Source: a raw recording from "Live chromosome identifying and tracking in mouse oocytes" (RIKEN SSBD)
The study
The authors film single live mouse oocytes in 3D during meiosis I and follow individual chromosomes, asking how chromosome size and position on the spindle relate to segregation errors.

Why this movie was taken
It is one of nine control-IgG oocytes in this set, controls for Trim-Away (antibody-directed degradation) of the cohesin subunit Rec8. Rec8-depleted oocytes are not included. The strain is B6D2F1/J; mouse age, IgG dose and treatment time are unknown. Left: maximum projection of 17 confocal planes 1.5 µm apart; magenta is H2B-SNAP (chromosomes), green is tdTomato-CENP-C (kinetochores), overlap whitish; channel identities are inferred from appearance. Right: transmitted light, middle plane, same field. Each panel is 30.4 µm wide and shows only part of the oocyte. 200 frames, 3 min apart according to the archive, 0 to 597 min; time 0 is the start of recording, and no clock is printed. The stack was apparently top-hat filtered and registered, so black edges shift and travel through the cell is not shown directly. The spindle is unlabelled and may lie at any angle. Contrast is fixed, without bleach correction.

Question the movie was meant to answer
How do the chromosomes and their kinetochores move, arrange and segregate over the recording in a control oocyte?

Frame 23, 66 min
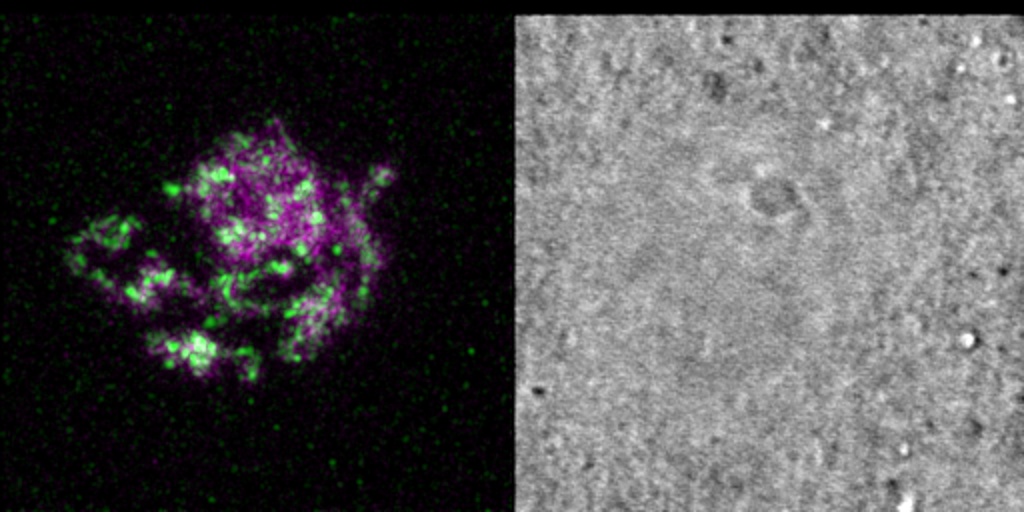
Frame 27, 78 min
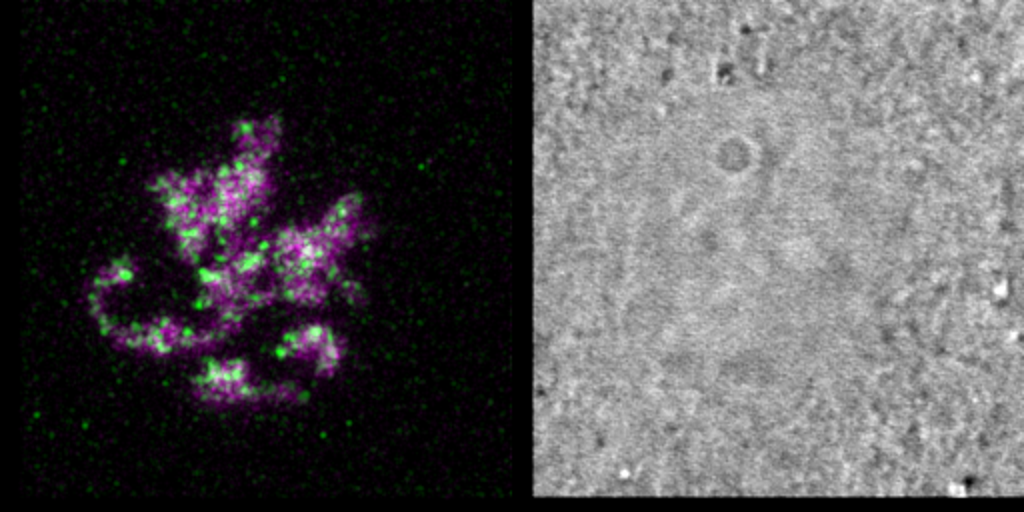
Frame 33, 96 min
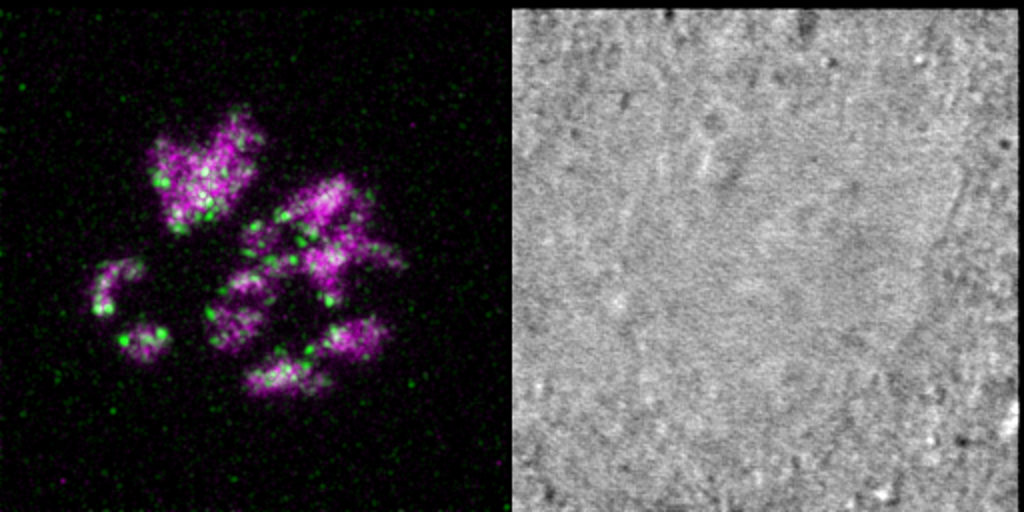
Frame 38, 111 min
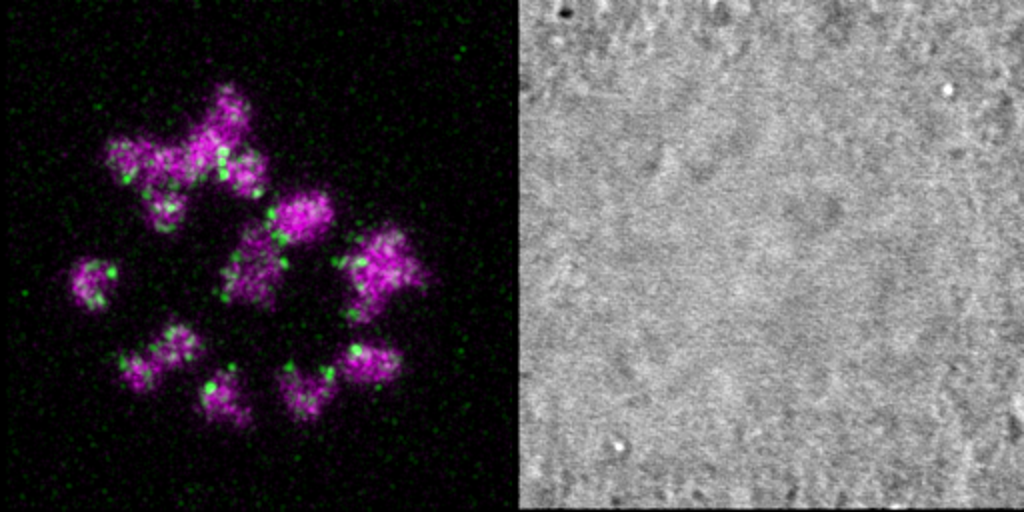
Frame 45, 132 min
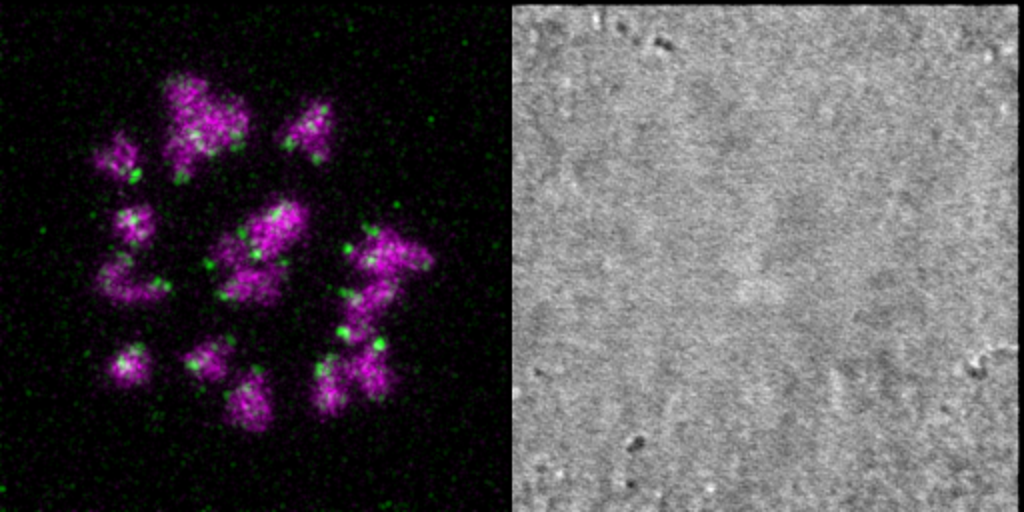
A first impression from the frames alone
Chromatin that wrapped the nucleolus may become the bivalent cluster that stays together longest and congresses late. Seen: at 66-96 min the nucleolar remnant in transmitted light overlies the upper chromatin mass. A mass in about the same place stays compact or lobed while most other bivalents separate. It is a cluster at 132 min, a trefoil at 210 min and paired bodies at 237 min, and it parts only at about 240 min, with one body still outlying. Known: mouse centromeres and rDNA-bearing chromosomes often associate with the nucleolus. Inference: nuclear position or sticky nucleolar residue could delay a bivalent's individualisation and spindle capture by 2-3 hours, making nuclear history a hidden source of misalignment risk. Continuity is not proven, because some bodies left and others joined between 111 and 210 min.

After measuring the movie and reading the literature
No proof that nucleolus contact delays egg chromosomes
In one control mouse egg cell the chromosomes beside the last visible scrap of the nucleolus began as a clump and were slow to look separate, but members left and rejoined, and only one of four late-aligning chromosomes clearly came from it, so a delay caused by the nucleolus is not shown.

The test that the claim needs, 3D tracks of every bivalent scored for nucleolar contact, cannot be run on these projections. The substitute for late congression came out against the claim: of at least four late outliers one is clearly from the cluster, one is uncertain and two are from elsewhere, with about 1.4 expected from its share of chromatin.

A fully grown mouse oocyte carries its chromatin as a shell around the nucleolus. At breakdown the shell collapses, chromosomes condense, and they form the prometaphase belt before congressing. The start of the reader's story is real: the nucleolar remnant lies inside the upper chromatin mass at 60-72 min and at its edge until about 90 min. That mass holds about a third of H2B signal at 96 min.

Followed frame by frame, the cluster at 210-237 min descends mostly or wholly from this mass, because the bodies that 'joined' had earlier left it. Descent is thus more continuous than the reader claimed, but the clump is not: bodies leave from 111 min, and three stand apart at 180-186 min.

Whether it stays together longest is mixed. From 111 min it remains multi-body until 252 min, longest of five seeds, the next reaching 237 min. Yet another component is larger in 26 of 49 frames, and from 132 min the central mass outlasts it, merging with the plate. In the other controls, two of three weakly agree that a shell-derived patch is last to separate and one disagrees; in one of the agreeing movies a sister patch from the same mass dispersed early.

The base rate is high. Before breakdown 58-68% of H2B signal lies within 2 µm of the nucleolus in projection, and just afterwards one component around the remnant holds 77-83% of chromatin area. A review states that all centromeres are on the karyosphere in such oocytes and that it remains recognisable for a time (PMC11503394). A shell-derived patch among the last to separate is therefore unsurprising. Maximum projection could also produce the later clumps, since neighbours on one arc of the belt overlap.

What is seen: early contact with the remnant, shared descent, and slow apparent separation in this oocyte. What is untested: physical cohesion after about 110 min, nucleolar stickiness, rDNA identity, any effect on errors. The best explanation is normal karyosphere disassembly plus persistence of initial neighbours. Late separation through nucleolar contact is not excluded (about 10%). The probable source paper (Takenouchi et al. 2024, identified) could not be read, and no paper linking nucleolar contact to congression time was found.

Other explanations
1. Nucleolar residue or heterochromatin stickiness slows local separation. For: contact at 60-90 min; longest run in this oocyte and late shell-derived patches in 2 of 3 others. Against: bodies leave from 111 min and rejoin; a sister patch in 20230118_1_L5 disperses by 90 min; 20221220_L14 disagrees. About 12%.
2. rDNA/NOR chromosome identity. Only NOR chromosomes are perinucleolar in non-surrounded oocytes, but all centromeres are at the karyosphere in surrounded ones. No label, untestable here. About 3%.
3. Projection overlap as the sole cause, with no contact at any time. The mass at 90-108 min is lobed and resolves progressively, so early contact is probably real. About 4%.
4. Registration or segmentation artefact: the relative arrangement changes smoothly between frames; about 1%.

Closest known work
Nearest opened: PMC11503394 (passages read), review of the mouse karyosphere. Same: chromatin shell round the nucleolus, gradual disintegration with a recognisable remnant, then the prometaphase belt. Differs: no tracking of shell-derived bivalents or link to separation or congression in the passages read. Left as new: only an unproven hint that shell-derived patches separate late.
PMC12457643 (passages read): Kif11 oocytes. Same: belt; it cites earlier stretching of inner than outer chromosomes, an alternative reason for delay. Differs: no nucleolar history in the passages read.
PMC13258745 (not opened; abstract): human mitotic chromosomes at the nuclear periphery or behind poles engage the spindle less efficiently. Start position as risk, but different cells and mechanism.
PMC4507009 (not opened; abstract): chromosome tracking in aged mouse oocytes; errors preceded by bivalent separation, not nucleolar history.
Checks found no paper linking nucleolar contact to delayed bivalent congression.

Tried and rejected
Automatic remnant detection is unreliable from about 84 min and in some earlier frames; the overlay in a check is used. Hough fits are invalid once the nucleolus shrinks or leaves the field (20230118_1_L5 frames 6-8; 20230118_2_L1 frames 5, 11, 12) and were ignored there. Component area can detect dispersal (18 components at 147-165 min in 20230118_2_L1) but cannot tell contact from overlap. Component-lifetime tracking went partly against my first reading and is reported; it is sensitive to seed time and to merging. My first count of agreement in other movies (at most 1 of 3) was raised to 2 of 3 for separation.

